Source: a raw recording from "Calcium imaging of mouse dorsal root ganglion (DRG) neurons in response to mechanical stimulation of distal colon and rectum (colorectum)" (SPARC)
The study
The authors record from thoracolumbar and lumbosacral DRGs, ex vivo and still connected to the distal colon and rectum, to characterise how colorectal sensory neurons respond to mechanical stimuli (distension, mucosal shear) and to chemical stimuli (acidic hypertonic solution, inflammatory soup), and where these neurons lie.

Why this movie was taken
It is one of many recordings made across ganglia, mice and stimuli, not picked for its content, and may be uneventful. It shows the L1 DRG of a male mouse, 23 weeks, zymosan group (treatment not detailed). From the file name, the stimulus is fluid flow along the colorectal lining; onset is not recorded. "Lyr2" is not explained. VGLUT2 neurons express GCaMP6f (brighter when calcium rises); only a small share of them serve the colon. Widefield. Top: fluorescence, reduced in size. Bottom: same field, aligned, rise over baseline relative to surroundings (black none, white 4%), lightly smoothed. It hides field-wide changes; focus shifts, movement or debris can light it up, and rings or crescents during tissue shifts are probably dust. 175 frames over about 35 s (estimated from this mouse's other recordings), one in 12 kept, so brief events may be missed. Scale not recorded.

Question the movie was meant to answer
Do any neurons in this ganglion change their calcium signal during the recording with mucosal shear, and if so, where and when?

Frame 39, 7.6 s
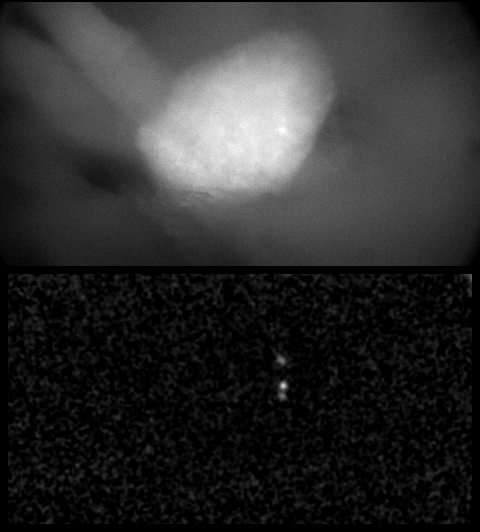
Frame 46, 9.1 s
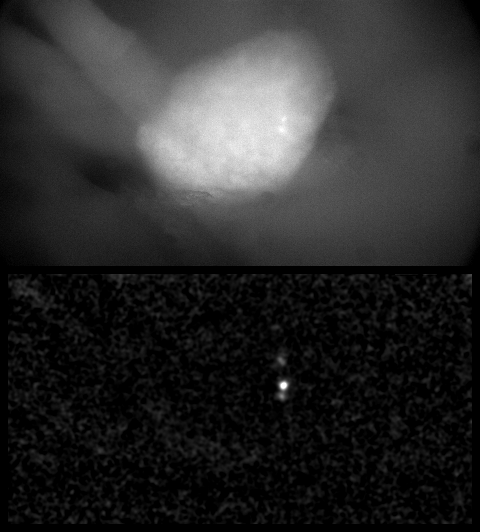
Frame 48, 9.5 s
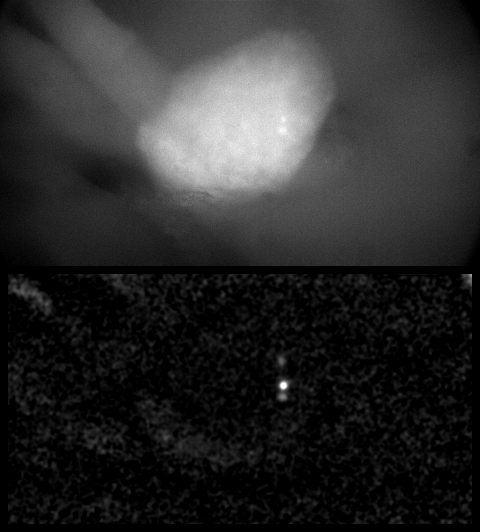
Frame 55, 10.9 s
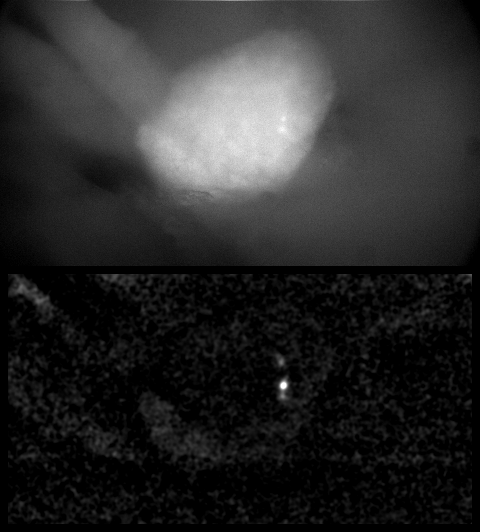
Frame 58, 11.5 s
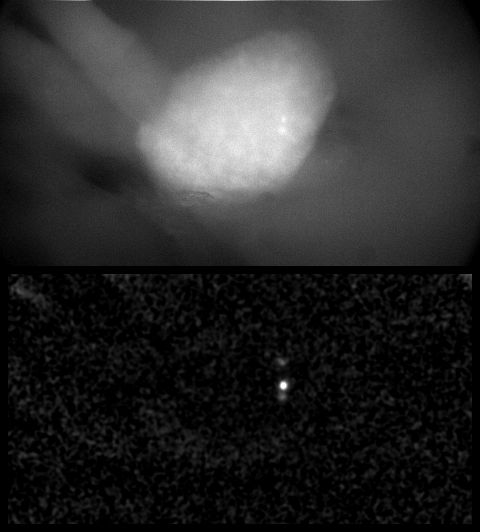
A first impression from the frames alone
One soma switches on within about 0.4 s and stays loaded with calcium for about 14 s. Frames: the soma is barely detectable at 7.2 s, is the strongest signal at 7.6 s, and holds about 8% in its own fluorescence until about 13 s. It reaches background by about 21.5 s, keeping the same position and compact shape. Known: GCaMP6f fades over roughly a second after a brief burst. Mucosal afferents are described as responding to luminal shear but not distension, usually with a brief burst to light stroking. Inference: a prolonged train, or very slow clearance, is needed. The earlier comparison found this cell flat in the companion recording, probably of distension. It is therefore the best candidate here for a shear-selective L1 afferent, or else an irregular spontaneous burster. Stimulus onset and target organ are unknown.

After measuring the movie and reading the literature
One neuron's 13-second calcium rise near tissue movement
In the one recording of this ganglion meant to capture fluid flow along the bowel lining, one sensory neuron brightened over about a second around the moment the tissue first moved and took about 13 seconds to fade, but other cells here do similar things without any visible stimulus and the same cell also began to brighten in one of four stretch recordings, so a response to flow is not established.

One neuron, in one recording, really does light up and stay bright. Next to the brightest cell, a compact soma rises 8.1% (SD 0.45%), while 277 control positions never exceed 0.43% on the same measure. The peak is the same without alignment, and the rise is plain without surround division. It is visible by eye.

What the data cannot settle comes first. There is no flow log, no second shear recording of this ganglion and no colon label. The one control available, activity before the tissue moves, came out against a simple evoked reading: 9 spots in 4 of 4 recordings change while the tissue is still, 4 of them rising. This ganglion is active on its own.

The timing in the observation needs correction. The rise takes about 1.3 s from 10% to 90%, not 0.4 s; the cell stays near peak to about 13 s, halves at 18 s and reaches 10% at 21.5 s. The fade follows a straight line or sigmoid better than an exponential, which suggests tapering input, but no spikes were recorded and slow clearance remains possible.

Tissue is still until 7.2 s, then shifts. The cell's onset lies within about two sampled frames of that, but three estimates disagree on which comes first. Distension recordings start with similar stillness and a sudden shift, so movement may mark valve opening; this is inference. I put a response to flow, filling or traction at 45%, a coincident spontaneous episode at 40%.

Shear selectivity is not supported. The cell is flat in 3 of 4 distension recordings but rises to about 3% in the fourth, just after a late tissue shift. Two other recordings with similar late shifts show nothing, so emptying of the bowel is no ready explanation. Nor is the long duration peculiar to this cell: in 17 hand-picked traces, 4 runs in 3 of 4 distension recordings outlast it.

The nearest paper that I opened, PMC7991386, reports shear-responsive thoracolumbar neurons with low-rate, spike-resolved firing; a review describes brief mucosal bursts. What is left as new is one 13 s episode of unproven cause. The published 3%-in-200-ms detector might pass over such a slow event, but testing that needs the full-rate file. The next experiment is repeated flow, distension and no-stimulus trials with a valve log and retrograde label.

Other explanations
1. Spontaneous slow episode that coincided with movement: about 40% (raised after). For: before first movement, 9 ganglion spots in 4 of 4 movies change (main 1, 2d 2, 4d 3, 5d 3), 4 of them rising, clearest (91,255) in 2d and (178,251) in 5d; C's own bump; C's 4d rise; other long episodes away from first movement, e.g. (128,300) in 7d and (94,281) in 2d and 4d. Against: 4 rises in 125 still frames predicts about 0.16 rises in any 5-frame window (my arithmetic, inference), so coincidence is uncommon but not rare. Some of the 9 are weak or are decays.
2. Brief train plus slow somatic calcium clearance as the main cause of the length: about 10%. For: no spikes recorded. Against: level for about 5 s, then non-exponential.
3. Movement, focus or brightness artefact: under 5%. Against: same peak unaligned, null positions, stable centroid, correlation of C with vertical jitter only -0.26 at indices 110-144. The 5% field dimming at indices 45-57 comes after the rise.
4. Neuron not serving the colon, or activated by nerve traction: a sub-case of the best explanation that these data cannot separate.
5. Non-neuronal signal: unlikely (VGLUT2-driven indicator; established knowledge).

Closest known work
Nearest: PMC7991386 (opened, excerpts): same preparation, indicator and lab, shear-responsive neurons in thoracolumbar ganglia; differs in describing low-rate, spike-resolved shear responses. Left as new: one 13 s episode in one L1 cell, of unproven cause.
PMC6513768 (opened, excerpts): shear-responsive mucosal and muscular-mucosal neurons by GCaMP6f; Figure 3C said to show a typical shear response (not viewable); L5-S1 only.
PMC6288476 (opened, excerpts): review; mucosal afferents generally silent, brief burst to light stroking; C lasts longer.
PMC11017743 (opened, excerpts): spontaneous calcium activity in L4 DRG neurons of inflamed mice with GCaMP6s; same kind as rival 1, other organ and indicator.
PMC6709205 (search result only): calcium transient parameters vary in parvalbumin DRG neurons.

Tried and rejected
Processing as the cause: the finding does not rest on the bottom panel; it survives without alignment, surround division or temporal smoothing. The 0.4 s switch was not reproduced in unsmoothed fluorescence; the panel's display range (white 4%) and smoothing may have sharpened its look (inference). One frame in 12 can hide spikes and leaves onset uncertain by at least 0.2 s, but cannot create a 52-frame plateau. An 8% rise measured over widefield haze understates the cell's own change. The 35 s excerpt cuts off C's 4d rise.
Automatic detection over the whole frame was swamped by border artefacts and dimming; within the ganglion it mixed cells with crescents and step-locked shading, so the only spot counts I use are those from the still period. Lyr1_2d and Lyr1_6d not examined (five-movie limit). An earlier draft put the evoked reading at 55% and said the rise preceded movement; checks do not agree on that order, so I dropped it. Searches gave no report of the same event.

